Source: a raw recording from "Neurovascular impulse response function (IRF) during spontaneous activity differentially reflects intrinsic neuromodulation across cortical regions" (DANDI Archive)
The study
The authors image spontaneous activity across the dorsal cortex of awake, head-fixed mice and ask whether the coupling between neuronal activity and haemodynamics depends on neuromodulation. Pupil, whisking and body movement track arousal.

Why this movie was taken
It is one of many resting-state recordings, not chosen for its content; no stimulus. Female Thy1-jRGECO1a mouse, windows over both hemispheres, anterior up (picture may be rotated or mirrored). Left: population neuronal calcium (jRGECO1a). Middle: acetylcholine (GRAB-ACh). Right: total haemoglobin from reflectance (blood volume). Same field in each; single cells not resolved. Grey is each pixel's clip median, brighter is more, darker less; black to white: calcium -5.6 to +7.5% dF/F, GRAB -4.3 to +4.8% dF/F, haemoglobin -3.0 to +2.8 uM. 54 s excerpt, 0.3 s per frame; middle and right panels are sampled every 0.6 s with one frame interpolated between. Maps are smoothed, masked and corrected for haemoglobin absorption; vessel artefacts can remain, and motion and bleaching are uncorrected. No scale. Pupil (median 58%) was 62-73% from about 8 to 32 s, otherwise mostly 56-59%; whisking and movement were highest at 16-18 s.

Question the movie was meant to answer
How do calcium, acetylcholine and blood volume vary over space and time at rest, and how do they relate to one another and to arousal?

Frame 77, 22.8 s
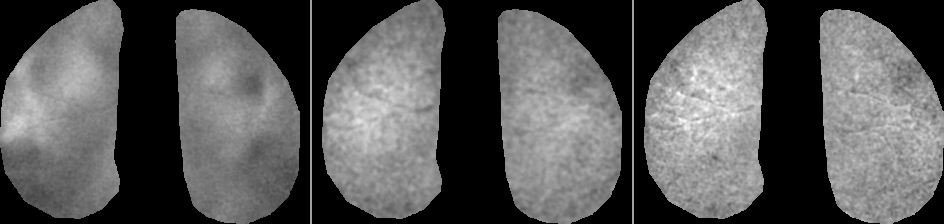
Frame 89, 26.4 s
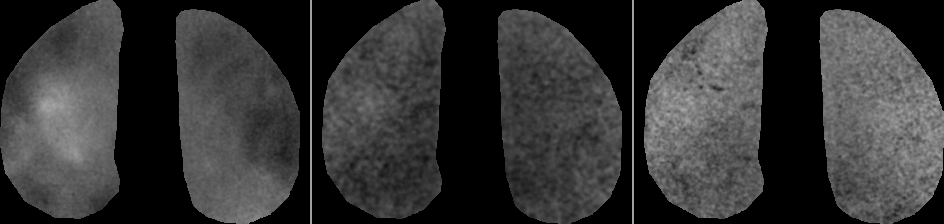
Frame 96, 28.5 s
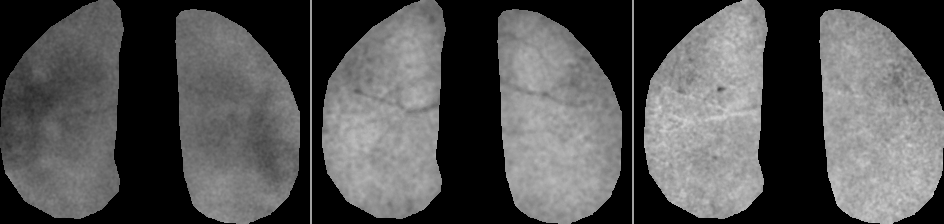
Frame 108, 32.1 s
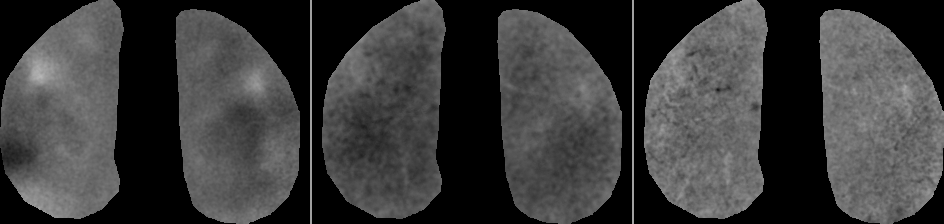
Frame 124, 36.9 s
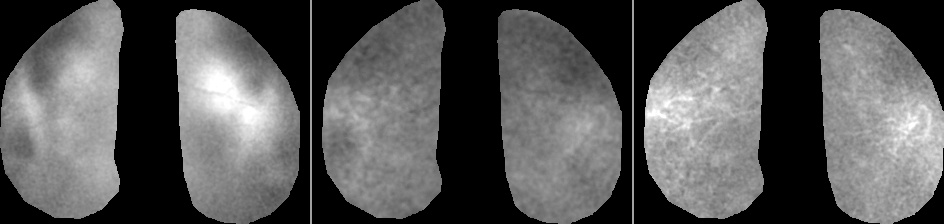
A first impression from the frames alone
Veins stand out in GRAB-ACh after blood-volume extremes, when total haemoglobin barely shows them: a possible accidental readout of venous oxygenation. Seen: converging vessels are starkly dark in GRAB-ACh at 21.6 s and dark at 33.9 s and 46.2 s, while absent or much weaker in total haemoglobin. Faint matching lines appear in calcium at 21.6 and 46.2 s. The haemoglobin minima came earlier, at about 20.4 to 21.0, 32.4 and 44.7 s. Bright vessel lines in GRAB-ACh at 24.6, 39.9 and 43.8 s likewise follow tissue or vessel blood-volume highs. The notes call this contamination, but its repeated timing looks orderly. Established: absorption depends on oxygenation as well as volume, and venous oxygenation follows upstream flow after a transit delay. Inference: the lines may report a delayed oxygenation wave in draining veins that an imperfect correction leaves behind; some apparent cholinergic dips would then carry a delayed vascular component that total haemoglobin cannot regress out.

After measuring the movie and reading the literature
Vein shadows in brain-signal movies trail blood volume
In six of six movies from four mice, large veins in the acetylcholine or noradrenaline picture carry leftover contrast tied to what the surrounding blood volume was about half a second earlier, a trace of blood rather than of transmitter; whether it reports vein oxygen was not tested.

Not tested, because the files were unavailable: whether the vein signal follows deoxyhaemoglobin, and whether raw fluorescence shows it. The oxygenation reading is therefore inference.

Blood absorbs the light used to read fluorescent sensors, so these movies are corrected for haemoglobin. The first reader saw midline-bound vessels darken in the acetylcholine channel just after blood volume dipped, when the blood-volume map hardly showed them.

The pattern is real. The leading fine-scale component of GRAB variation draws these vessels. At 21.6 and 33.6 s they are dark in GRAB with haemoglobin contrast near zero; at 46.2 s haemoglobin shows them too. Vein contrast follows tissue blood volume with r 0.88 after 0.6 s, beyond circular-shift and phase-randomised nulls. Seven of seven vein minima trail a tissue minimum by one sample, though only seven of thirteen tissue minima have such a follower. When the veins lost volume at 10.8-12.6 s they stayed near baseline in GRAB and darkened later. Profiles exclude displacement.

It is hardly acetylcholine. The same veins appear in calcium in six of six movies and in a mouse with a noradrenaline sensor. In six of six movies, four mice, tissue blood volume 0.6 s earlier keeps a partial correlation of 0.46-0.77 with the vein signal after the veins' own and same-time tissue haemoglobin are removed.

The delay is not the whole story. In Thy1_211 and one Thy1_207 movie the veins' own haemoglobin at the same instant is the better predictor, and the order of events is at chance in Thy1_211. Clean order is limited to three movies from two mice; overall 51 of 68 minima come after. So there is an immediate volume part and a delayed part, in proportions that differ between animals.

Known optics offers a cause for the delayed part. Veins change deoxyhaemoglobin strongly with little change in total haemoglobin, and path-length-based correction leaves minor vessel artefacts (PMC5003860). A related system paper estimates both haemoglobins and corrects with assumed path lengths (PMC11177117), which could fail inside a thick vessel. Mis-corrected venous volume remains a serious rival. Arteries should lead; with held-out masks they do in four of six movies, but not in this mouse.

Whether tissue acetylcholine carries the same residue is untested. What is new is modest: a repeatable delayed vein residue in corrected resting sensor maps. The practical lesson is to mask veins and not to use total haemoglobin alone to judge the correction. The decisive test is vein HbR against raw and corrected fluorescence in the archive.

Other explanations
1. Venous volume or diameter change, mis-corrected: about 33% as the main cause of the delayed part, and it probably supplies the immediate part. For: zero-lag vein HbT r 0.54-0.94 in the five GRAB-ACh movies, best predictor in two. Against: near-zero vein HbT at 21.6 and 33.6 s with strongly dark GRAB veins; partial r 0.46-0.77 for earlier tissue HbT after removing vein HbT. Noise in vein HbT would weaken this removal.
2. Motion or focus: under 3%. Symmetric monopolar profiles; same delay in both hemispheres; tested in the main movie only.
3. Perivascular acetylcholine: under 2%. Same lines in jRGECO1a, and in a GRAB-NE mouse. Red-green crosstalk could carry some of the calcium match.
4. Scaled copy of global GRAB: about 3%. CV R2 0.30 against 0.76 in the main movie, though r is 0.87 at 0.6 s in one Thy1_207 movie.
5. Clipping: rejected, r 0.87 on unsaturated frames.
6. Coincidence of smooth series: rejected, p at most 0.0055 in 6 of 6.

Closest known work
Nearest: PMC5003860 (opened, passages). Same: veins change HbR strongly with little HbT change, later in the response; corrected fluorescence keeps minor vessel artefacts. Left as new: in corrected resting GRAB-ACh, GRAB-NE and jRGECO1a maps the residue has a component locked to tissue blood volume 0.6 s earlier, and total haemoglobin in the same vein can miss it.
PMC11177117 (opened, passages): same indicators, correction method; no vein-delay analysis in the passages read.
PMC12119086 (opened, passages): blood volume and oxygenation contaminate GFP and GRAB signals; the passages read do not treat a venous delay after correction.
PMC11931294 (opened, passages): early HbT fall in midline draining veins at locomotion; resembles the dark HbT veins at 10.8-14.4 s; no fluorescence sensor in the passages read.

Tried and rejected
Against my reading: vein HbT at zero lag predicts better in Thy1_211 and one Thy1_207 movie; event order is at chance in Thy1_211 (6/14 minima, 5/13 maxima) and loose in Thy1_207; only 7 of 13 HbT minima in the main movie are followed by a GRAB vein minimum. Held-out artery masks do not lead in either Thy1_153 movie; the earlier artery mask was circular. Calcium contrast with a wide mask equals its null (0.27 vs 0.26). In GRAB-NE, PC1 is an anterior patch and gave a misleading -0.80, so PC2 was chosen by eye; there CV R2 is only 0.11 despite r 0.50. Vein masks were taken from GRAB itself; held-out halves keep a peak at 0.6 s in five movies and 1.2 s in the sixth.
Could processing have made it? Median subtraction, masking and the excerpt cannot create a delay between panels; interpolated frames were left out of GRAB and HbT. Snapshots every 0.6 s can alias heartbeat and breathing, and panel-specific smoothing can weaken HbT veins relative to GRAB. Calcium at 0.3 s gives the same delay, compared with HbT interpolated to 0.3 s. The authors' correction is itself the probable source.

